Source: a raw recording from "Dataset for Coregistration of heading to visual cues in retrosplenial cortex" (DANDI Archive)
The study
Awake mice are head-fixed under a two-photon microscope inside an air-floated circular chamber with visual cues on its wall. A motor turns the chamber and the mouse walks along with the floor, so its heading relative to the cues changes while its head stays still. The authors ask how retrosplenial cortex aligns the sense of heading with visual landmarks.

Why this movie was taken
It is one of many recordings, in local neurons or incoming axons, under different cue and light conditions; here identical cues are on opposite walls. It was not chosen for what it shows and may be uneventful. Female mouse SKKS090; excitatory cell bodies and neuropil express GCaMP6s (Slc17a7-Cre; brighter when a neuron fires). One grey fluorescence panel, 1.82 µm per pixel. The clip is an excerpt, 0 to 53.7 s, 180 frames, about 0.3 s apart (3 raw frames averaged, 2x2 binned, lightly smoothed, fixed contrast; no motion or bleaching correction). Chamber still 0 to 3.8 s, then turning at about 19 degrees/s to the end; full turns completed at 23.5 and 42.7 s. Heading starts at 155 degrees. Whether the lights were on is not recorded.

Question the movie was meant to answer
Does the activity of individual neurons change when the chamber turns, and does it bear any relation to heading relative to the cues?

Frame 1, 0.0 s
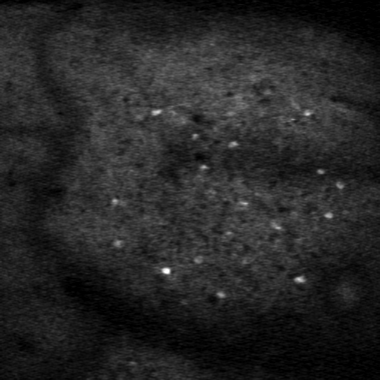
Excitatory neurons of retrosplenial cortex, a midline area that links visual scenes with the animal's sense of direction, fill this field, and their cell bodies sit in a felt of dendrites and axons that also carries GCaMP6s. When a neuron fires, calcium enters and the indicator brightens; because GCaMP6s decays over a second or so, a bright soma reports recent firing, not single spikes. In other work only about a tenth of retrosplenial neurons are classic head-direction cells, and the area is wired to the anterior thalamus and postsubiculum, which carry heading, and to visual areas (PMC10932540). The head-fixed mouse will now be given a changing heading relative to the walls, with identical cues opposite each other, so a cell following the cues alone could respond twice per turn, while one holding a unique heading should respond once.

With the chamber still at 155 degrees, the population looks sparsely active: roughly 18 compact somata stand out from dim neuropil, while many small dark spots are probably nuclei of quiet neurons or capillaries in cross-section. The broad dark bands are probably shadows of surface vessels, which dim cells beneath them. One frame cannot separate firing from high resting indicator, so these cells are only candidates for activity until they change.

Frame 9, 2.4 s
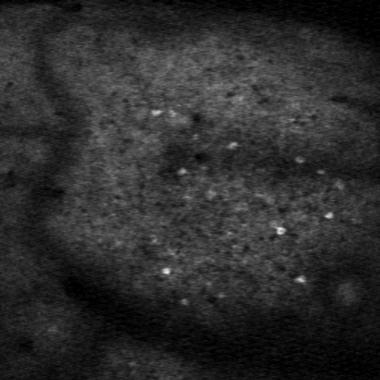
The active set of neurons is turning over although the chamber is still and heading stays at 155 degrees, so this turnover cannot come from rotation. One neuron right of centre fires: its soma brightens within about a second and stays lit as a ring around a dark centre, because GCaMP6s is largely kept out of the nucleus. A neuron at the edge of the central vessel shadow also brightens from about 0.9 s, and another within that shadow is clear by 2.4 s.

Meanwhile at least six somata lit at the start fade over one to two seconds, as expected when firing stops and calcium is cleared. Gains and losses among close neighbours, with vessels and several bright cells unchanged, argue against a focus shift. Probably internal state, small movements or ongoing network input drives this. The few steady cells may be firing persistently or simply have high resting indicator. Any heading response must therefore recur at matching headings to stand out from this background.

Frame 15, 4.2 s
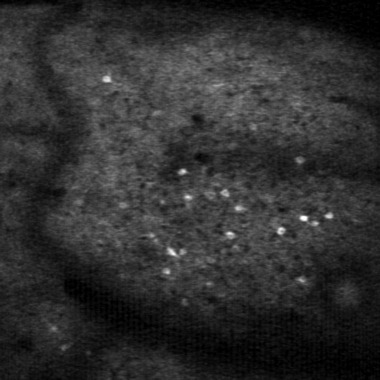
A new group of neurons starts firing, but most of it is recruited before the chamber moves at 3.8 s. Below the central vessel shadow, an elongated cell, probably a soma with part of a dendrite, brightens from about 2.4 s, as does a soma to its far right. A ring-shaped soma and several others follow by 3.3 to 3.6 s and keep climbing. GCaMP6s lags spiking, so rotation cannot have started these rises. A change in arousal, walking or shared network input is more likely, though none is measured here.

Two cells fit the onset better: an isolated soma near the left vessel is barely detectable at 3.6 s and bright at 3.9 s, and a faint cell below the shadow jumps over the same step. They might respond to motion, but the first may already have begun to rise by 3.6 s, one coincidence amid this turnover is weak evidence, and heading has changed by only about 5 degrees. Meanwhile the pair above the shadow and a cell within it fade, while the earlier ring-shaped neuron stays lit. Surrounding neuropil brightens only slightly, so recruitment remains selective.

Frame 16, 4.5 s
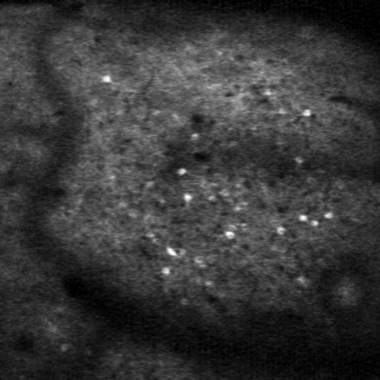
A surge of shared activity sweeps the population 0.7 s after the floor starts turning, with a small tissue movement mixed into it. Neuropil across the whole field brightens by about a sixth in one step, and about ten somata above, inside and below the central vessel shadow jump within 0.3 s while only one or two fade. A simple exchange of focal planes should lose cells as readily as it gains them, so real firing probably dominates. In other mice, many retrosplenial neurons follow the speed of head rotation through vestibular input, even when turned passively (PMC8823706); bracing, walking or arousal could also recruit them, and none is measured here. Heading has changed by only about 10 degrees, so a heading response is the least likely cause.

The plane has probably moved slightly too. A triangular ring-shaped cell below the shadow almost vanishes in one step, too fast for GCaMP6s, which takes a second or so to decay, and a thin dark branch, probably a small vessel, appears beside the brightest new soma. The elongated cell and the isolated soma near the left vessel keep their shape and signal, so the shift is small, but the exact onset of any one new cell is uncertain here.

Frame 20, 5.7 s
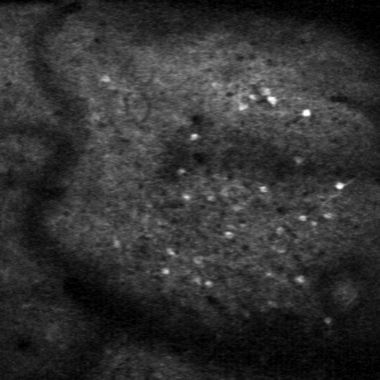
The active set is passing from one group of neurons to another as the chamber turns, now about 32 degrees from its starting heading. The clearest recruit lies at the far right, by the lower edge of the central shadow: its soma is faint at 4.5 s, clear by 4.8 s, and climbs until about 5.7 s while lighting a thin process, probably a dendrite, as expected if calcium builds up over repeated spikes. A tight cluster above the shadow brightens by 4.8 s and stays lit, as does a soma inside the shadow.

Meanwhile the elongated cell, several somata below the shadow and the isolated one near the left vessel dim over one to two seconds, a pace that fits calcium clearance. That last cell therefore does not sustain its signal through rotation. Neuropil also sinks back from its surge at a similar pace, which fits a brief shared burst followed by calcium clearance. A curved capillary sharpens, so slow drift in focus may contribute, but neighbours changing in opposite directions favour real firing changes. Heading, motion and arousal all remain possible causes until the same headings return.

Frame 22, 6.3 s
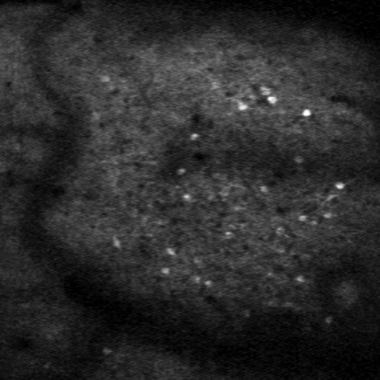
Firing is becoming concentrated in fewer neurons as the chamber reaches about 43 degrees from its starting heading. In the cluster above the central shadow, the lower soma brightens in steps while a close neighbour fades almost into the neuropil and a third stays bright. Such opposite changes within a few cell widths suggest separate inputs to each neuron rather than a shared drive. Below the shadow, several somata continue to dim at a pace that fits calcium clearance. Across the large lower vessel, a dim soma appears by 6.0 s and persists, and another beside the lower left vessel is gaining signal.

Focus is probably still drifting, so small changes are uncertain: neuropil dims broadly, the curved capillary fades, and the far-right neuron loses its upper process while a process below it sharpens. That neuron's soma also dims slightly, which could mean its firing is waning or its plane is shifting. The brightest isolated soma above the shadow barely changes across these headings, so it shows no heading preference yet.

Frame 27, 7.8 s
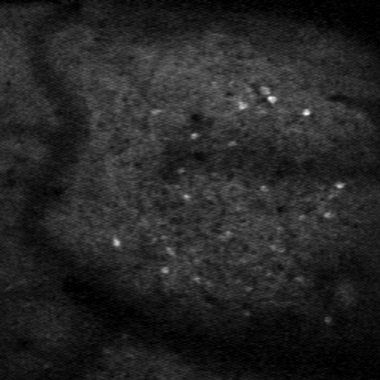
The active set of neurons keeps shrinking as the chamber reaches about 71 degrees from its starting heading, but one neuron begins a clear response. A soma beside the lower left vessel, climbing since about 5.4 s, steps up at 6.6 s and stays lit while most of its neighbours dim, so general brightening or a shared drive cannot explain it. Its sustained signal suggests repeated firing; heading tuning is only one explanation. If it follows the cues alone it should brighten again near 15 to 16 s, when the opposite wall gives a matching view, whereas a unique heading response should wait until about 25 to 26 s.

A faint soma inside the central shadow emerges at 7.5 s, and another above and to its left at 7.8 s, too late to separate from focus drift. Several somata below the shadow fade over about a second, and the far-right neuron's lower process weakens. Two bright somata above the shadow persist, still without a clear heading preference.

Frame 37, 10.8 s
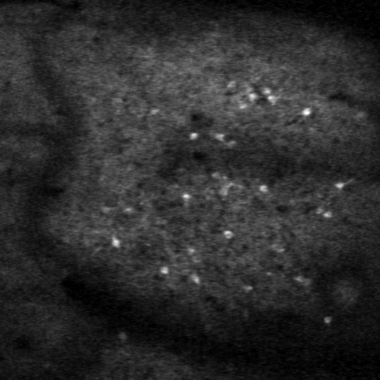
Many neurons join the active set abruptly as the chamber passes about 125 degrees from its starting heading, ending a sparse phase that lasted to 10.2 s. By 10.8 s a ring-shaped soma below the central shadow, probably the one lit from 3.3 s, a soma inside the shadow and several cells around the upper cluster stand out, and neuropil brightens by about a quarter. Shared input or arousal could do this, since GCaMP6s can rise within 0.6 s. The thin dark branch beside the isolated bright soma and the far-right neuron's upper process return at the same step, so the tissue has probably shifted too. Yet almost no lit soma is lost as the others appear, which favours real recruitment over an exchange of planes.

Slower changes are better evidence of firing: one soma above and one inside the shadow climb from about 9.3 to 10.2 s, then dim as others brighten. The neuron beside the lower left vessel has stayed lit across roughly 80 degrees, so any heading tuning would be broad. A burst tied to the cues should recur near 20 s, one tied to unique heading only near 30 s.

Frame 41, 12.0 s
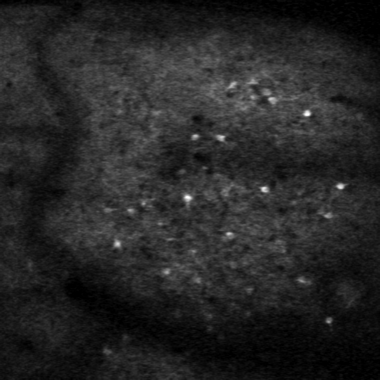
The burst that began by 10.8 s is subsiding into a smaller active set as the chamber reaches about 147 degrees from its starting heading. Neuropil and fine processes stay bright to about 11.4 s, then dim with many somata, including the ring-shaped cell below the central shadow and two nearer the lower vessel. A brief shared input or arousal change followed by calcium clearance would fit, but the thin dark branch beside the isolated bright soma vanishes by 11.1 s, so focus has moved again and part of the change is not firing.

One neuron below the shadow goes against this decline: its soma, with a short process probably part of a dendrite, brightens by 11.1 s and stays bright while its surroundings fade, suggesting continued firing. A matching cue view comes near 21 s, the same heading near 30.5 s. The neuron beside the lower left vessel dims a little with the field but remains lit, so its broad response has not clearly ended.

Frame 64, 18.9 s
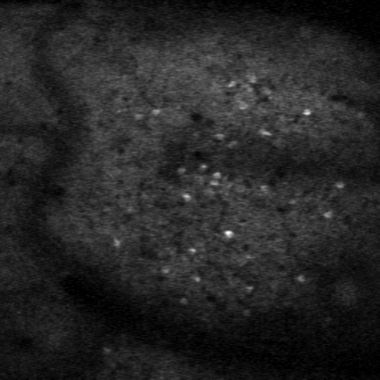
Activity passes from one set of neurons to another as the chamber reaches about 276 degrees from its starting heading. The neuron with the short process stays bright to 14.4 s, then dims, as does the pair in the upper part of the central shadow. At the shadow's lower edge, one soma brightens by 16.5 s and a close neighbour by 17.7 s, which suggests separate inputs. The clearest response is a soma farther below, almost dark at 15.9 s, modest at 16.5 s and among the brightest by 17.7 s. It is probably the ring-shaped cell that also lit at 3.6 to 4.5 s and at 10.8 s, at very different headings, so one preferred heading does not explain it; a matching cue view should come near 27.5 s, the same heading near 37 s.

Focus probably still alternates: the far-right neuron and a branched process beneath the shadow weaken together at 14.4 and 18.9 s, while two somata near the upper left vessel appear. The strong responder stays bright across the latter shift, favouring firing.

The neuron beside the lower left vessel dims after about 14.4 s and shows no clear second rise near 16 s, which argues weakly against simple cue following.

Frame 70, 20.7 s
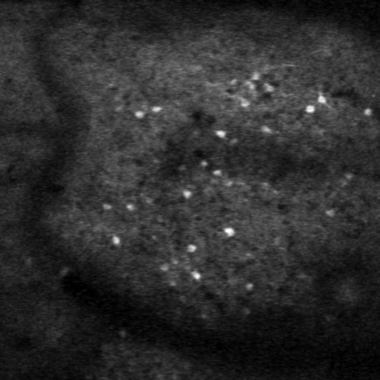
Another group of neurons lights up together as the chamber reaches about 308 degrees from its starting heading, while the brain itself moves. At 20.4 s the isolated bright soma is smeared, and by 20.7 s cells across the field are displaced together by about 4 µm while fine processes sharpen. In the same step a soma appears at the far right, two emerge near the left vessel, and a triangular neuron beside the isolated one, its upward process (probably an apical dendrite) faint since 19.2 s, gains a bright soma. Many cells brighten in this step and almost none is lost, so shared firing probably adds to the movement, as when a mouse braces or steps.

Earlier changes suggest firing more strongly. Near the upper left vessel one soma brightens by 19.2 s and its neighbour mainly by 20.1 s, while a soma in the upper central shadow climbs from 19.2 s. The strong responder dims only slightly, so it spans at least 55 degrees.

This comes about half a turn after the 10.8 s burst, as cue following predicts, but both coincide with probable tissue movement. The neuron beside the lower left vessel also brightens again, weakening my case against cue following.

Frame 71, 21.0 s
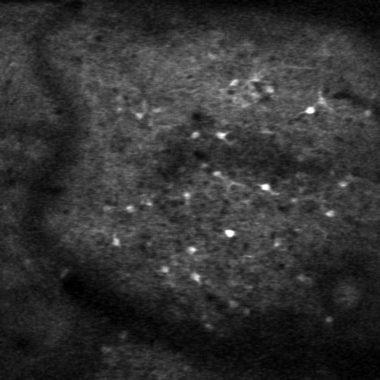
The brain has probably moved along the optical axis again, while a broad burst of firing is still building. Within 0.3 s the triangular neuron's soma blurs but its processes remain, the far-right soma weakens and the pair near the upper left vessel fades, too fast for GCaMP6s decay. The isolated bright soma and one in the upper central shadow gain thin processes, probably dendrites. Some neurons that appeared at 20.7 s therefore owe much to the plane. Neuropil across the field has nonetheless gained about a quarter since 20.4 s and more cells brighten than fade, which movement alone explains poorly.

At the shadow's lower edge, a bright soma appears between processes already faintly visible at 20.7 s. It lies well to the right of the neuron with the short process from 11.1 to 14.4 s, so it is a different cell. This soma, a left-hand neighbour in the upper shadow and one near the lower right edge of the tissue all brighten here, as they did by 5 to 6 s and again by 11.1 s, so the same neurons join bursts at very different headings. That suits a shared movement or arousal input better than heading or cue following. The strong responder stays bright across the shift, so its continued activity is better supported.

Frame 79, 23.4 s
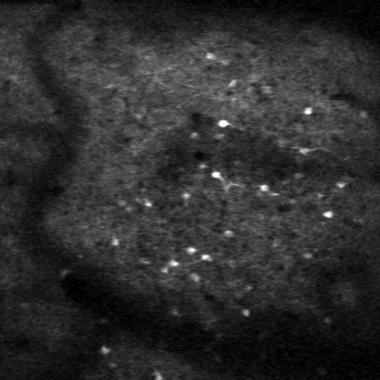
One set of neurons hands over to another as the chamber completes its first turn, returning to the starting heading. The strong responder dims from about 21.9 s and is weak by 23.4 s; having been prominent since 17.7 s, it covered roughly 80 degrees before declining at a pace that fits calcium clearance. A soma just above the central shadow does the opposite, climbing from faint at 21.0 s to among the brightest by 23.1 s while its close neighbour fades, which suggests separate inputs. A soma on the shadow's lower edge also brightens mainly after 22.2 s, as does one of two below the shadow; the other had begun by 21.3 s.

At 22.2 s, and weakly at 22.8 s, the triangular neuron's soma and the far-right soma return as the tissue shifts, probably brief changes of focus, but the gradual climb continues through them. Slow drift remains possible, since the triangular neuron's processes then fade and other dendrites sharpen. The new soma above the shadow should brighten again near 32 s if it follows cues, or only near 42 s if it follows unique heading.

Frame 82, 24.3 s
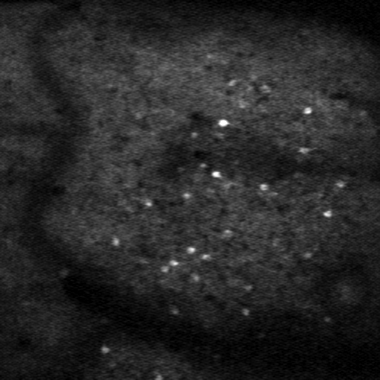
The tissue is probably drifting along the optical axis again, and most of this interval's change comes from that rather than from a handover between neurons. Thin dendrites fade first and most: the branched process beneath the central shadow, the fine process on the bright soma at its upper margin and the one at the far right all weaken together, largely by 24.0 s. Their thicker somata mostly remain. Processes of separate neurons losing signal together fit a moving plane better than several cells falling silent at once.

The two brightest somata, at the shadow's upper and lower margins, hold through this, so their continued signal is better supported. The uppermost soma fades over about 0.9 s, slowly enough for calcium clearance, but its process goes too, leaving the cause open.

Headings just past the start have now returned without a recruitment like that at 3.0 to 4.2 s. This supports an origin in arousal or network input rather than heading, although the planes may differ.

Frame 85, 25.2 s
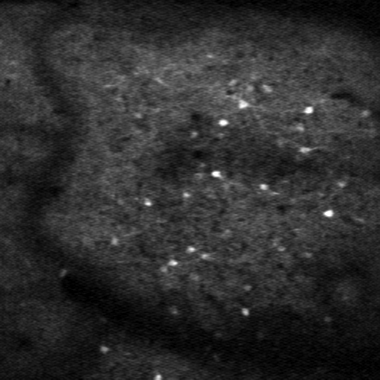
Two overlapping processes seem to be at work about 32 degrees into the second turn: a few neurons probably gain calcium, and the tissue then moves back toward an earlier focal plane. At 25.2 s fine dendrites or axons sharpen together near the upper left vessel, above the shadow and at the right. Such widespread reappearance fits movement better than simultaneous firing, and supports the opposite drift inferred at 24.3 s.

A triangular soma at the lower left of the upper cluster brightens in two steps, at 24.6 and 25.2 s. It lies far from the triangular neuron beside the isolated soma seen at 20.7 s, which stays faint here, and sits where a cluster neuron was lit near 6 s. Its first step precedes the sharpening of the processes, so firing is plausible. A far-right soma returns faintly by the last step, as at 20.7 and 22.2 s, which probably reflects the plane.

Firing is also plausible for the soma at the bottom edge, beyond the large vessel, which brightens from 24.6 s, before the processes sharpen. The two bright somata bordering the shadow persist. Heading now matches about 5.5 s, but shifting planes prevent a reliable cell-by-cell comparison.

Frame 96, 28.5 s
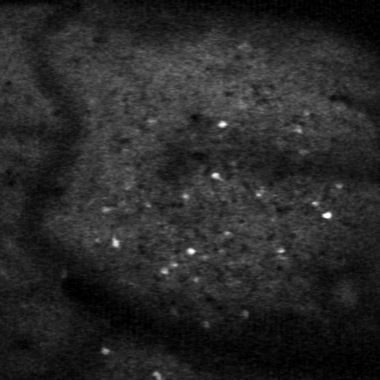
Activity shifts from the neurons above the central shadow to scattered cells below it as the chamber reaches about 92 degrees into its second turn. The key event is a soma beside the lower left vessel, probably the one that lit at 5.4 to 6.6 s: dim at 25.2 s, it strengthens to about 27.3 s and remains bright. This return near the first-turn onset heading fits the unique-heading prediction, but it was just as bright at 20.7 to 22.5 s, at a very different heading, so tuning is not established. Its main step, at 26.7 s, is shared with a soma near the lower vessel and one at the lower right, which suggests a common input or tissue movement.

Above the shadow, the triangular soma of the upper cluster and the bright isolated cell to its right fade over about two seconds, a pace compatible with calcium clearance. Their neighbours' processes and the neuropil also fade, especially after 27.3 s, so drift probably contributes. A close pair nearby brightens by 27.0 s before dimming, which suggests some separate firing. The strong responder brightens again near 27.5 s, where a matching cue view was due, but reaches only about half its earlier level. The two bright cells bordering the shadow show no heading preference here.

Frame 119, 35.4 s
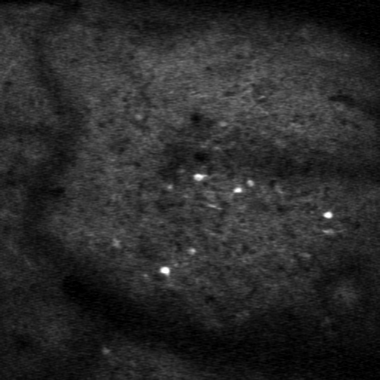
Firing passes from the cells bordering the central shadow to a new group along its lower edge as the chamber turns from about 92 to 224 degrees into its second turn. The earlier bright soma there fades by 30.9 s while a separate neighbour with a short sideways process climbs until about 34.2 s. This is not the neuron with a short process lit at 11.1 to 14.4 s, which lies below it and dims over this interval, though the same headings have returned. The newcomer was dark throughout the first turn, so neither unique heading nor cue following explains its onset. Two more somata join by 33.6 to 34.2 s, but fine processes sharpen with them, so focus probably contributes. A soma near the lower vessel brightens by 30.9 s, before that sharpening, favouring firing.

The neuron beside the lower left vessel dims from about 30 s, at an earlier heading than in the first turn, so any tuning is loose. No burst like that at 10.8 s recurs near 30.5 s, weakening a heading explanation for it. The upper bright soma shows no rise near 32 s and fades by 33.0 s, against simple cue following. The steady far-right soma sits near the display's ceiling, which could hide a preference.

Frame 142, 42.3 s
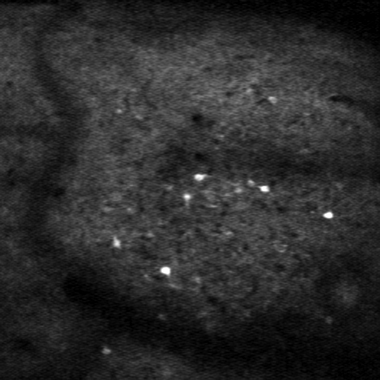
Firing passes between close neighbours along the lower edge of the central shadow as the chamber approaches the end of its second turn. One soma fades gradually from 37.8 s while another, a few cell widths to its right, emerges at 37.8 s and is among the brightest by 42.3 s. Farther left, a soma climbs from 36.6 s and regains a short process, probably a dendrite; it is probably the neuron lit at 11.1 to 14.4 s, now at headings more than 100 degrees away. Opposite changes over several seconds, with the bright soma nearby holding steady, suggest separate inputs better than a focus shift. The right-hand soma lies where one jumped at 21.0 s, at a similar heading, but that cell was also lit near 5, 11 and 15 s, so its return is weak support for tuning.

Other tests go against simple tuning. The strong responder stays dim from 37 to 41 s, when its best heading returns. No strong soma reappears just above the shadow, as unique heading predicted near 42 s. Probably the same neuron beside the lower left vessel brightens again at 42.3 s, outside its earlier main range. The thin dark branch and its isolated soma return faintly, so the plane may have shifted late. Somata near the lower vessel and at the far right stay bright, without evident preference.

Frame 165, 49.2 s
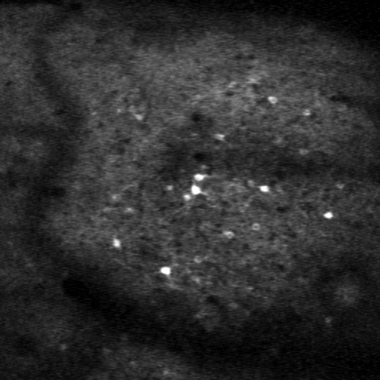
A broad group of neurons switches on late, after a phase in which the same few bright somata dominate until 48.0 s, and one neuron leads it. A soma squeezed between two bright cells at the central shadow's lower edge, only faint from 46 to 48.0 s, lights strongly by 48.6 s, before the rest, which favours firing of its own. By 49.2 s, about 122 degrees into the third turn, a soma inside the shadow, several above it and a ring-shaped one below join, and neuropil brightens by almost a fifth with no lit cell lost. Shared input or arousal could recruit them within GCaMP6s's rise time, but the thin dark branch beside the isolated upper soma is lost by the end, so a plane shift probably contributes.

This recruitment falls near the heading of the 10.8 s burst, which tempts a heading explanation; its absence near 30 s argues against a consistent one. The neuron beside the lower left vessel weakens after 42.3 s and brightens again by 47.1 s, within its earlier range but after a rise outside it, so this is weak support for tuning. Next to the squeezed soma, the neuron with a short process dims, while the far-right soma holds without evident preference.

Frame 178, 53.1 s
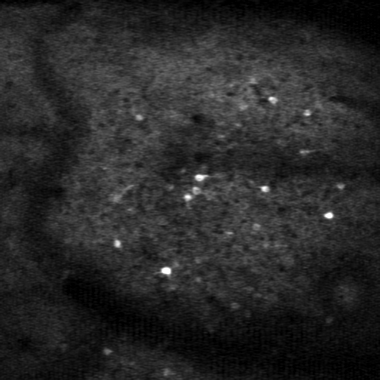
The late burst is subsiding, and part of it now looks like real firing. The soma squeezed between two neighbours at the central shadow's lower edge stays bright to about 51.0 s, then falls to little more than half by 53.1 s, when it is a dim ring, a pace that fits calcium clearance, while both neighbours stay bright. The thin dark branch beside the isolated upper soma comes and goes during this decline, so a plane shift does not explain it. A soma in the upper shadow fades gradually, the ring-shaped cell below fades after a second small rise near 51.6 s, and neuropil dims.

Near the right-hand vessel, a triangular soma with a long curved dendrite appears by 49.8 s and is almost gone by 51.9 s. It is probably the triangular neuron of 20.7 s, seen then at nearly the opposite heading as cue following would allow, but the tissue moved both times and it stayed dark on other passes through those views. The neuron beside the lower left vessel dims slightly near 196 degrees into the third turn, roughly where its first-turn phase ended, although its second-turn phase ended earlier. Several bright cells simply persist. Individual activity changes throughout rotation, but fewer than three turns with a shifting plane leave heading tuning unproven.

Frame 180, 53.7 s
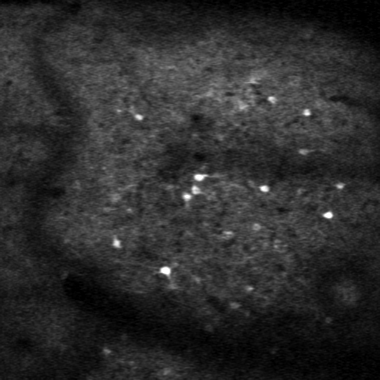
One neuron probably fires as the excerpt ends, while a small tissue shift confuses the rest. The soma near the upper left vessel brightens by 53.4 s and stays bright at 53.7 s, starting before the wider reappearance of fine processes, which favours calcium entry. Its own short process appears in the same step, however, so focus could contribute. If it is one of the pair lit near 19 to 20 s, it is now active about 80 degrees from that heading and not at the opposite view, so neither simple rule fits.

By 53.7 s the brightest soma near the lower vessel shows a descending process, probably a dendrite, and fibres sharpen around the shadow, while the curved process farther left fades. These opposite changes fit a new plane. The squeezed soma also brightens partly, so its fade after 51 s was not final. The other bright cells persist, and the clip ends about 207 degrees into the third turn with heading tuning unresolved.

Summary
Excitatory retrosplenial neurons receive visual, head-direction and body-state input. GCaMP6s reports their firing as calcium signals that outlast spikes by a second or so. In this mouse a sparse set of neurons was active at any moment, and its membership kept changing. Turnover began while the chamber was still, with several cells brightening from 2.4 to 3.6 s. A field-wide surge followed 0.7 to 1 s after rotation began: neuropil at 4.5 to 4.8 s stood about a quarter above its earlier level, and many somata rose while almost none fell. Activity thinned until 10.2 s, and similar bursts came at 10.8, 20.7 to 21.3 and 49.2 s. One strong responder was prominent from 17.7 s and faded by 23.4 s. Later, close neighbours below the central vessel shadow exchanged activity (30.9 to 42.3 s). The tissue also shifted with each burst, most at 20.7 to 21.0 s (about 4 µm sideways), so slow rises and falls, bursts that lose almost no cells, and neighbours changing in opposite directions are the best evidence of firing.

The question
The movie answers this partly. Individual neurons change activity during rotation, and the population surges as rotation starts. In three other recordings of the task neuropil also peaked near 4.5 s, by 7 to 13%, though in two of them rises that large recurred later. A response to turning, walking or arousal is likely, but turnover also preceded rotation and one onset per clip cannot separate these.

No heading relation was found. Across 95 cells, activity in the second turn did not resemble the first at matching headings (median correlation -0.11, no better than misaligned headings), although modest tuning added artificially to the same traces was detected. The plane shift between turns could still hide tuned cells. The strong responder also lit near 4.5, 11 and 49.5 s at other headings and stayed dim when its best heading returned. The neuron beside the lower left vessel brightened near 6 and 27 s at similar headings, but was as bright near 22 s at a very different one.

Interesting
First, the same neurons joined bursts at 4.5 to 6, 11 and 21 s, at very different headings, each time with brain movement. Walking or arousal could drive both. I am fairly confident of the shared membership but not of the cause. Recording pupil, paws and floor speed through repeated starts and stops would test this.

Second, close neighbours changed in opposite directions, most clearly at 37.8 to 42.3 s. They may receive different inputs, or inhibit each other through interneurons. I am moderately confident that firing changed, but know nothing of the wiring. Volumetric imaging, then stimulation of one cell while recording its neighbours, would help.

Third, some neurons stayed bright for longer than a turn: a far-right soma, lit throughout, brightened further at 20.7 to 21.9 s and stayed near the display's ceiling, and one at the shadow's lower edge, dark for the whole first turn, stayed lit from about 33 s to the end. They could fire persistently, or the plane could have moved onto them. My confidence in sustained firing is low. A structural reference label or targeted electrical recording would distinguish these.

